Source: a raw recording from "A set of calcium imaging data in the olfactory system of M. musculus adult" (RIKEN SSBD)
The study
In vivo two-photon GCaMP imaging of the adult mouse olfactory system, from sensory neurons to mitral/tufted (M/T) cells, comparing activity during nasal airflow and during odors at several dilutions.

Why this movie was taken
It is one of a series of trials with benzaldehyde or valeraldehyde under periodic (artificial sniffs) or continuous airflow. Here: benzaldehyde 1:100, continuous airflow (read from file labels; the odor itself may be pulsed). Filmed are olfactory bulb M/T cells, inferred to be dendrites in glomeruli; GCaMP variant not recorded. Both panels show the same 509 x 24 µm strip, 0.66 µm per pixel. Top: gray fluorescence, fixed contrast, lightly smoothed. Bottom: dF/F against the mean of 47-52 s, 4 µm blur: black no change, red +30%, yellow +80%, white +150% or more, blue -25%, cyan -50%. 207 frames, 0.106 s apart, each the mean of 3 scans, cover 47.0-68.8 s of a 76 s recording. Stimulus times are not recorded; odor onset at about 54 s is inferred from sampled trials of the series. No motion or bleaching correction; detector offset not subtracted. The narrow strip crops structures.

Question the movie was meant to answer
Does M/T cell calcium signal change around the inferred odor time under continuous airflow, and if so where, when, in which direction and for how long?

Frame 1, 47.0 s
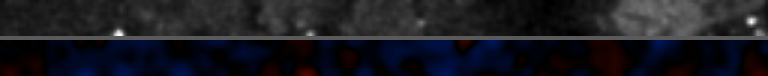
Mitral and tufted cells, the output neurons of the olfactory bulb, are being filmed, probably where their apical dendrites branch into tufts inside glomeruli. In the mouse bulb, each glomerulus gathers axons of sensory neurons expressing one odorant receptor. Those axons release glutamate onto the tufts, while periglomerular and granule interneurons inhibit the M/T cells, so an odor can raise or lower their firing. GCaMP reports the calcium entering as they depolarise, and a fall is visible only if a cell has tonic calcium to lose. Continuous airflow removes the sniff rhythm, which normally paces sensory input both through odor delivery and, in many sensory neurons, through mechanical sensitivity to airflow. The trial asks what benzaldehyde does to M/T activity without that pacing.

The cells are now at rest with respect to odor, about 7 s before the inferred onset. One broad, textured patch of neuropil near one end of the strip is brightest, probably a glomerular tuft with more GCaMP or higher resting calcium; dimmer neuropil fills much of the rest, and the few compact bright spots could be small somata or dendrites cut across. Calcium lies close to baseline everywhere, with only weak, scattered deviations of both signs that suggest noise or slight spontaneous fluctuation, and no glomerulus-sized region stands out as active.

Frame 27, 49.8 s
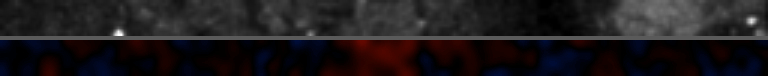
Several glomeruli probably flicker spontaneously before the inferred odor time, most often one territory near the middle of the strip. Averaged over this tuft, calcium rises only about 5-8% at 47.4, 48.4, 48.8 and 49.8 s, and falls back near baseline at 48.0 and 49.3 s. One such flicker would pass for noise, but these return to the same patch of neuropil, roughly 45-55 µm across, whose outline stays put, which argues against tissue movement.

Other territories flicker too, each at its own time: the outermost neuropil away from the bright tuft rises about 7% near 47.7 s, and the neuropil between it and the middle of the strip about 7% near 49.5 s. The bright tuft stays within about 5% of baseline.

In other work, M/T tufts of one glomerulus are synchronised by shared sensory input, bursting external tufted cells, gap junctions and glutamate spillover, so spontaneous bursts could light up a whole tuft together. Basal glomerular activity in awake mice also depends partly on airflow-evoked sensory firing (PMC13116878), which steady airflow might sustain without a rhythm. Any odor response here must exceed these fluctuations.

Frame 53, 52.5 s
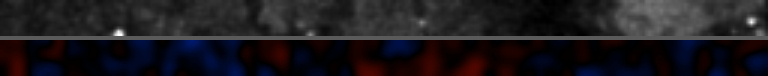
The M/T network remains in its pre-odor state, and the middle glomerulus pauses briefly between flickers. Its raised calcium at 49.8 s is gone by 50.1 s, and the tuft then stays below its mean until about 51.2 s, lowest near -8% at 51.0 s. This shallow dip is weak evidence for inhibition: the reference period includes the tuft's own earlier rises, so simply resting between bursts would read as slightly negative. A pause in spontaneous tufted-cell bursting or sensory input could explain it, but so could noise.

The pause is not lasting silence, because the tuft rises again by about 6% at 52.0 s, the size of its earlier flickers. The neuropil between the middle and bright tufts flickers as well, by about 7% at 50.5 s and about 5% at 52.0 s, so weak spontaneous activity is not confined to one glomerulus. No sustained response precedes the inferred odor time.

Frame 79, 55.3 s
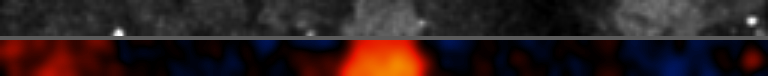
Benzaldehyde has probably now reached the epithelium and is driving the middle glomerulus. After flickers of at most about 9% (54.1 s), its M/T tuft is still at baseline one frame earlier, then stands at about +45%, locally +55%, at 55.3 s. This far exceeds its spontaneous rises and fills the same territory, with the neuropil itself visibly brightening. A rise within about 0.1 s across the whole tuft fits synchronous glutamate release from converging sensory axons, probably amplified by external tufted cells and dendritic coupling. Calcium would then enter through voltage-gated channels and NMDA receptors.

The outermost neuropil at the end away from the bright tuft rises too, by about 10% on average, possibly as a second, weaker responder. It had reached about +6% one frame earlier, but that is no more than its own flicker. The bright tuft stays near or slightly below baseline, so the response is selective and unlikely to be a global focus shift. With odor onset only inferred, a large spontaneous burst remains possible until the response proves sustained.

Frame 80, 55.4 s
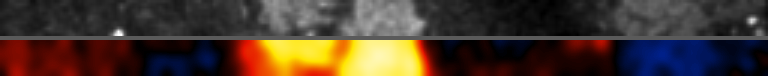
Benzaldehyde now appears to be recruiting a second glomerulus, directly beside the middle one on the side away from the bright tuft. Its M/T neuropil was near baseline at 55.3 s, yet one frame later it stands at about +75% on average, and textured dendritic structure emerges in the fluorescence. The middle tuft keeps climbing, to roughly +115%. The neighbour lagged by about 0.1 s, perhaps because its receptor is less sensitive to benzaldehyde or its M/T cells reached burst threshold later; excitation spreading from the first glomerulus is less likely but not excluded. Joint recruitment makes an isolated spontaneous burst less plausible, and compact landmarks staying largely in place argues against a large sideways shift.

The bright tuft's dip has become more uniform, about 10% below baseline, possibly the start of lateral inhibition or of reduced sensory input. It must persist to count. The far-end neuropil is still only weakly raised and has not followed the strong responders.

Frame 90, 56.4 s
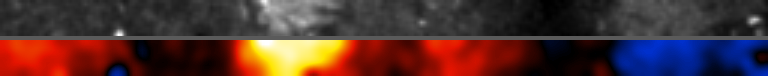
The two excited glomeruli now part ways: benzaldehyde gives the middle one a brief burst and its neighbour a longer response. The middle tuft peaks near +115% at 55.4 s, then falls steadily to about +14% by 56.4 s, halving in roughly half a second. Much of that slope could be calcium clearance and GCaMP unbinding, so firing may have dropped abruptly. The neighbour averages about +120% by 55.6 s, beyond +150% in its core, and still averages about +95% at 56.4 s, so simple odor removal is unlikely. Receptor-specific adaptation, failure of overdriven sensory axons to keep firing, or GABAergic feedback onto the middle tuft could explain the difference.

The bright tuft falls to about -20% by 55.7 s, partly recovers, and dips again near 56.3 s. The outermost far-end neuropil peaks near +35% at 55.8 s and +24% at 56.4 s, and a thin process at the neighbour's outer edge brightens at 55.6 and 56.2 s. These repeats, all about 0.6 s apart, could mark pulsed odor arrival, although two cycles cannot establish a rhythm.

A rise of about 25% between the middle and bright tufts at 56.4 s coincides with slightly shifted compact landmarks, so movement could contribute.

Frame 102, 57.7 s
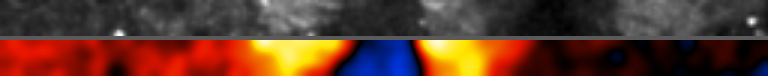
The middle glomerulus now passes from excitation into suppression, while a third glomerulus, on the side facing the bright tuft, joins the response and several tufts begin to follow a shared 0.6 s rhythm. The middle tuft crosses baseline near 56.8 s and reaches about -15% by 57.7 s, still deepening. Slow GCaMP decay cannot undershoot baseline, and this dip exceeds its earlier resting lows. Its M/T cells have therefore probably lost tonic firing, through GABA from periglomerular or granule cells, loss of sensory input, or after-hyperpolarisation.

The third tuft climbs in steps about 0.6 s apart, from about +25% to about +75%, locally above +100%, so the rise at 56.4 s was not mainly movement. A less sensitive receptor or early inhibition that lifts could explain its lag. The neighbour sags to about +75% with the same ripple.

The bright tuft dips near 56.8 and 57.5 s and returns to baseline in between, in step with the third tuft's troughs. No such rhythm existed before the response, although airflow was already continuous, so odor arriving in pulses probably paces these tufts. In other work M/T cells follow 2 Hz odor pulses (PMC9145232). The bright tuft may therefore be briefly suppressed by each pulse.

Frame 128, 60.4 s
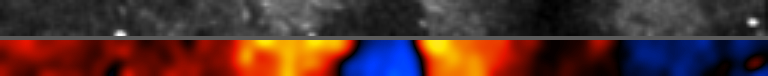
Benzaldehyde now holds two M/T tufts excited on either side of a suppressed one, and most territories pulse every 0.6 s. The first-recruited neighbour swings between about +50 and +80% and the third glomerulus between about +55 and +90%, so both are still being driven. The middle tuft hardly pulses and sinks to about -20 to -25%. Having lasted more than 3 s, this is hard to explain by after-hyperpolarisation following its brief burst. Continuing GABAergic inhibition or persistent loss of sensory input fits better; in other work, M/T suppression nearly always came with suppressed glutamate input (PMC8059884), which favours lost input.

The bright tuft swings between about -12 and +13%, dipping once per cycle while its mean drifts up toward baseline. A thin process beside the neighbour brightens during these dips and fades between them, peaking roughly 0.2 s before the bright and third tufts. Territories peaking at different moments, a middle tuft that barely moves, and landmarks that shift by only a fraction of a micrometre within each cycle all argue against focus movement. The rhythm also starts only with the response, which argues against breathing. Repeated odor pulses probably excite some tufts and briefly suppress the bright one, so its inhibition is real but intermittent.

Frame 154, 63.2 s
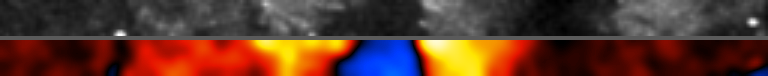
The odor pulses appear to end near 61.1 s, yet the M/T tufts do not return to rest. The last shared trough comes at about 61.0 s, some 6 s and ten cycles after the response began, and from then on no tuft keeps the 0.6 s rhythm. The third tuft, which had swung between about +50 and +85%, rises smoothly to about +90% by 61.7 s. The neuropil beyond the first-recruited neighbour climbs from swings of about +12 to +30% to a steady +30%. The bright tuft climbs from its last dip, about -9%, to about +15%, then settles near +10%. All three level off at or above the top of their earlier swings, as if each pulse had been briefly suppressing them and this brake was now released.

The neighbour settles near +65% and sags slightly, and the thin process at its edge dims. The middle tuft stays at about -20 to -25% with no rebound, so its suppression does not need continued pulsing.

Excitation without pulses could come from odorant lingering in the nose, slowly deactivating sensory neurons, or reverberating bulb activity. The outermost far-end neuropil, in contrast, falls to about +5-10%, as expected of a response tied to the pulses.

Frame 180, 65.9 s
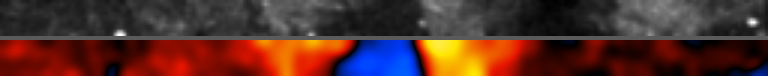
The excited M/T tufts weaken slowly, several seconds after the pulsed drive stopped. Between 63.2 and 65.9 s the first-recruited neighbour sags from about +60% to +45% and the third tuft from about +80% to +67%, with no 0.6 s rhythm. The middle tuft's burst halved in about half a second earlier, so this slope is not indicator decay after input ended. In companion valeraldehyde trials the excited tufts fall from above +100% to below +15% within about a second of the last pulse, so persistence is not a general property of these tufts. Benzaldehyde lingering at the epithelium, slow sensory deactivation or self-sustaining bulb activity could each hold the excitation up while it declines.

The middle tuft stays near -25%, with no rebound, even as its flanks weaken. Inhibition recruited by those flanks may be saturated, but the loss could instead come from reduced sensory input.

The neuropil beyond the first-recruited neighbour also fades, from about +30% to +18%, while compact landmarks hold still and the bright tuft stays slightly above baseline. This favours a real, weak response there, although bleaching or slow focus drift could contribute.

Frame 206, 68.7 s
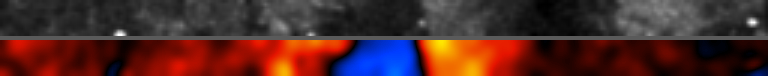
Benzaldehyde's pattern outlasts both the pulsed period and the filming: two M/T tufts remain excited around a suppressed one, about 13 s after the first response and more than 7 s after the 0.6 s rhythm ended. The first-recruited neighbour has sagged to about +15-50% and the third tuft to about +40-65%. This slow decline, with no abrupt step, fits lingering odorant, slowly deactivating sensory neurons or persistent bulb activity better than ongoing pulsed delivery.

The middle tuft stays near -25%, without recovery or rebound, for about 12 s in all. Its boundaries with the flanks remain sharp, suggesting glomerulus-specific inhibition or input loss rather than a general drift. In companion periodic-airflow trial data, the same tuft follows each airflow cycle before benzaldehyde and stops following it afterwards, which favours lost sensory input but does not exclude strong inhibition.

Within the first-recruited neighbour, a narrow band stays highest, perhaps dendrites with stronger calcium entry or lower resting fluorescence. The neuropil beyond it holds about +15%, and the bright tuft stays slightly above baseline.

M/T calcium therefore changes in both directions under continuous airflow. Since neither sign ends before filming does, these durations are minimums.

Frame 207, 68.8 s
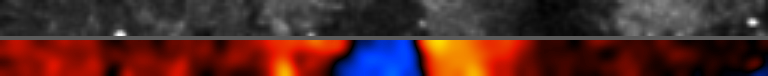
The M/T network does not visibly change in this last 0.1 s: the first-recruited neighbour and the third tuft remain excited, and the middle tuft between them stays near -25%. The largest difference is in the outermost far-end neuropil, which brightens patchily from roughly +12% to +18%. This is no more than its usual flicker, so it is not a new response.

Benzaldehyde's probable effect is therefore still in force when filming stops, well after the 0.6 s pacing of the tufts ceased. Lingering receptor drive or persistent bulb activity could sustain the two excited tufts, while inhibition or lost sensory input holds the middle one below its resting calcium. The movie cannot separate these causes, nor show when either state ends.

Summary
Mitral and tufted (M/T) cells carry olfactory bulb output. Their dendritic tufts probably lie in the filmed glomeruli, where sensory axons excite them and interneurons inhibit them. Before the inferred odor time several tufts flickered by less than 10%, the middle one most often. At 55.3 s the middle tuft jumped within about 0.1 s, peaking near +115% at 55.4 s. A neighbour followed about 0.1 s later and averaged +120% by 55.6 s. The middle tuft fell below baseline near 56.8 s and settled near -20 to -25%. A third tuft, on its other side, rose from about 56.3 s. Until about 61.1 s the neighbour, the third tuft, the bright tuft and the far-end neuropil were modulated every 0.6 s, about ten cycles, probably by odor pulses; the bright tuft dipped with each. When this rhythm stopped, the bright tuft rose slightly above baseline and the third tuft to about +90%. The two excited tufts then weakened slowly, to about +15-65%, while the middle stayed suppressed to the end at 68.8 s.

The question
Yes, M/T calcium changes shortly after the inferred odor time, in both directions. The middle tuft rises for about 1.5 s (55.3 s frame), then stays suppressed for about 12 s (57.7, 63.2 and 68.8 s). The two flanking tufts stay raised for about 13 s (first-recruited neighbour, from 55.4 s) and 12 s (third tuft). These durations are minimums. The bright tuft is suppressed intermittently from 55.4 to 61.0 s, and far-end neuropil is weakly raised. Airflow was continuous, yet the response was paced at 0.6 s for about 6 s, so the odor was probably pulsed; sustained changes outlast the pacing by more than 7 s. A repeat benzaldehyde trial shows the same order and signs, and valeraldehyde gives a different pattern. Attribution to benzaldehyde is therefore well supported, but stimulus times are unrecorded and no blank was compared.

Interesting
First, the middle tuft bursts and is then suppressed. Feedback or lateral GABA could quench it, or its sensory drive could collapse, for instance if strongly driven sensory axons can no longer fire. In a companion periodic-airflow trial this tuft follows each airflow cycle before benzaldehyde and not afterwards, and in other work M/T suppression usually came with suppressed glutamate input (PMC8059884). I am confident of the sequence, not the cause. Imaging sensory axon calcium or glutamate in the same glomerulus, then blocking GABA-A and GABA-B receptors locally, would separate these.

Second, the tufts respond in order: middle, neighbour about 0.1 s later, third about 1 s later. Latency could encode receptor sensitivity, or early inhibition could delay the third tuft. The order repeats in a second trial, but its meaning is a guess. Trials across dilutions with recorded valve times would show whether lags shrink as concentration rises.

Third, the pattern survives the end of pulsing, whereas tufts excited by valeraldehyde in companion trials fall within about a second. Benzaldehyde may linger in the nose, or bulb activity may sustain itself. Recording odorant at the nostril together with sensory axon calcium after the last pulse would tell these apart.

